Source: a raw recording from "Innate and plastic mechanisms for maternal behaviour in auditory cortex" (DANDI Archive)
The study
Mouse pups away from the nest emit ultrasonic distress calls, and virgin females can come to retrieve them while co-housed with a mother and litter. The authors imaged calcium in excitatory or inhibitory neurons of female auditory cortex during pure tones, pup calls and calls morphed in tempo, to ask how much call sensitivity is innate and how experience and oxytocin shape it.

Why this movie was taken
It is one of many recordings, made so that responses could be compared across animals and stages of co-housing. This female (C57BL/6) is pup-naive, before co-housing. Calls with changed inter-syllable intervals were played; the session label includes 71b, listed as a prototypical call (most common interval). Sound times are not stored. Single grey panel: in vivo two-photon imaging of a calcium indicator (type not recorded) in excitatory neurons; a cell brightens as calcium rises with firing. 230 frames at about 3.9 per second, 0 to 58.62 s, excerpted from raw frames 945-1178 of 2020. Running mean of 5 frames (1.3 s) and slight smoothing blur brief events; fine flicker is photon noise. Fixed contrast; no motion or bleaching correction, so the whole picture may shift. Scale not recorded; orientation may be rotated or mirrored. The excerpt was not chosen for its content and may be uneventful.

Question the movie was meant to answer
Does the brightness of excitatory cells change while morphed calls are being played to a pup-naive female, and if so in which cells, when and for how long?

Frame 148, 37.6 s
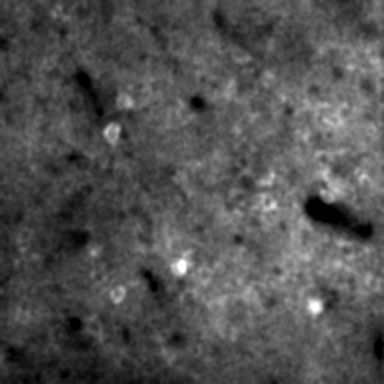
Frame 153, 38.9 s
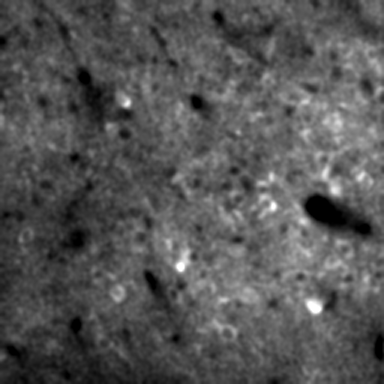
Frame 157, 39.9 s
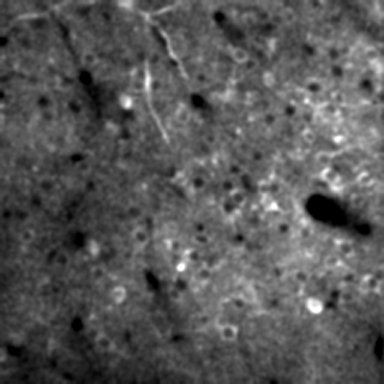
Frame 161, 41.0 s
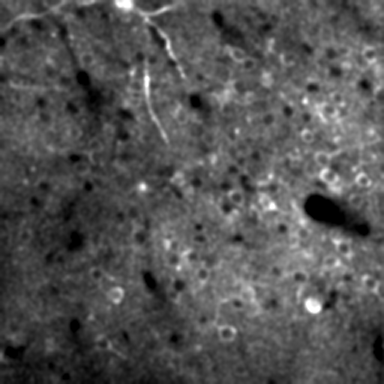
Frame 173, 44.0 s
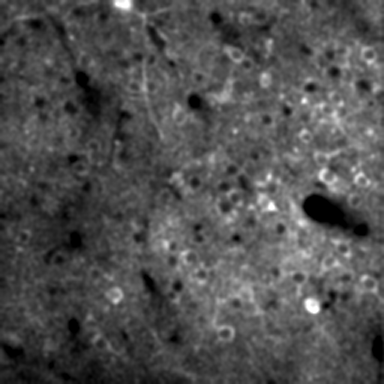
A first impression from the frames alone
The neurite event looks like a flat-topped pulse about as long as the averaging window, so the calcium event may be much briefer. Seen: the processes are barely traceable at 39.4 s, strong from about 39.9 to 41.0 s and faint by 41.5 s; the event near 22 s has a similar width. Known from the recording: each frame is a mean of 5 frames (1.3 s). Inference: a plateau of about 1.3 s with a fast start and end is what one or two very bright raw frames would give. The neurite event could then be a single short burst, or a single frame in which the plane jumped onto the processes. Several roughly 1 s events elsewhere (the ring at 8.2 s, the spots near 18.7 s, the pair near 46 to 47 s) face the same ambiguity, so their durations are upper limits.

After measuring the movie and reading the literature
Two neurite flashes outlast the movie's averaging blur
Undoing the movie's five-frame averaging shows that the two flashes of nerve branches near 22 s and 40 s each spanned three to five camera frames, about one second, so neither is a single bright frame stretched by the averaging, although some other flashes really are only one or two frames long and tissue movement may have shaped the first.

What could not be settled comes first: the true raw frames are not supplied, there is no depth reference or activity-independent channel, sound times are absent, and the source paper could not be opened.

The first reader asked whether the neurite flash is an event of about a second or one or two frames smeared by the five-frame mean. Successive running means fix the difference between raw frames five apart, so raw regional brightness can be estimated. The averaging certainly alters these events: it widens them by about 40 %, from 0.79-1.27 s to 1.38-1.60 s. It did not create them. The displayed trace is a hump, not a plateau. With the mean undone, the second event reads 166, 559, 875, 1201, 1039, 601, 372, 229, 102 at frames 156-164, and the first is similar. Raw frames above half-height number four in five of five structures for the second event and five, five, five, five and three for the first. Injected one- and two-frame pulses came back at their true width. Matched nulls exclude one frame in 10 of 10 structure-events and two frames in 9 of 10; the left branch in the first event is the exception. The fits cannot tell a smooth decay from a four-frame box in the second event.

Cause is less certain than duration. In the second event the branches fade in a nearly still field, which argues for calcium. In the first, the picture slides about three pixels and back in step with the brightness, and the surrounding field matches worst at the peak, so movement may have shaped it. A cell body at the edge brightens with both and outlasts the branches; that they are one neuron is inferred.

The same branches flash in another baseline recording of this mouse, averaged over only three frames: 10 bouts, five with three or more raw frames above half and five with only one or two. A bout at frame 122 lies in a steady field and spans five frames.

So the reader's caution is half right. It fails for the two flashes it was built on, by its own criterion, but holds elsewhere: the ring at 8.2 s recovers as two frames, as do 10 of 39 other short events here at one or two frames. Firing may have been shorter still than the fluorescence.

The nearest paper opened, PMC6974354, already reports dendrites brightening with their cell body, slower somatic signals and movement mimicking dendritic signals. Nothing biological is left as new.

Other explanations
1. One or two bright raw frames stretched by the mean. Against: above. For: left branch, first event, is not firmly separated from two frames; 5 of 10 sister bouts are that brief, including the small ones of mean amplitude 250-520. For these two events about 3 %; for other short events often right.
2. A single plane jump onto always-bright processes. Against: second event fades in a nearly still field; displacement returns near the same value at frames 125 and 131 with branches dark (51, 58 v 802 at frame 88), though the cell body was also dim then, and equal displacement does not prove equal depth. As sole cause about 5 %.
3. Calcium rise shaped by movement. For: in the first event, recovered raw x shift runs from -3.1 px (frame 83) to +0.2/+0.3 (88-89) and back to -2.8 (93), in step with brightness, and the field matches other frames worst at the peak (0.70-0.72 at 87-89, 0.75-0.78 around); a small rebound at frame 95 comes as shift returns to +0.3. The second event's rise overlaps a shift from -1.5 to +0.3 (frames 157-159), and the small bump near 171 lies at a displacement maximum. Not separable, since no activity-independent channel or depth reference exists. As a contributor: about 45 % first event, 25 % second.
4. Clipping. At frame 160, 4 % of vertical-branch pixels and none of the right or diagonal branch clipped; cell body up to 19 % at sampled frames, and a flat ceiling in rec_15980849.

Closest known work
Nearest: PMC6974354 (opened): layer 5 V1 neurons, GCaMP6s; soma and dendrite transients highly correlated, slower in soma, movement can mimic dendritic signals. Same: branches brighten with a cell body, soma slower. Differs: area, layer, and an activity-independent motion marker.
PMC6821494 (opened; abstract): most dendritic transients coincide with global events; soma and dendrite decay times differ.
PMC6664352 (opened): review; single-spike decay 550 ms GCaMP6s, 142 ms GCaMP6f; larger volume slows somatic decay.
PMC7318612 (opening only): z-motion artefacts and correction.
Left as new: nothing biological; only the check that these two flashes are not averaging artefacts.

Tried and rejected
Single dominant raw frame: none in 5 structures, 2 events. Field similarity as a depth test: only about 0.8-0.86 between distant frames, so it cannot identify an identical plane; recovered raw-frame motion was then measured and weakened the first event. Undoing the mean is unreliable where the plane moves: the cell near yx (102,124) gives isolated one-frame spikes (1392, 2045) at frames 138-157. Zigzags in recovered traces shorten the counted width, so the counts of 1-2-frame events (10 of 39 here; 35 of 43 in rec_15980849, 0 of 10 in rec_15980873, 1 of 21 in rec_15980954) are descriptive. Correlation of neurite brightness with shift (x 0.29, y -0.41) is weak and rests on few events.

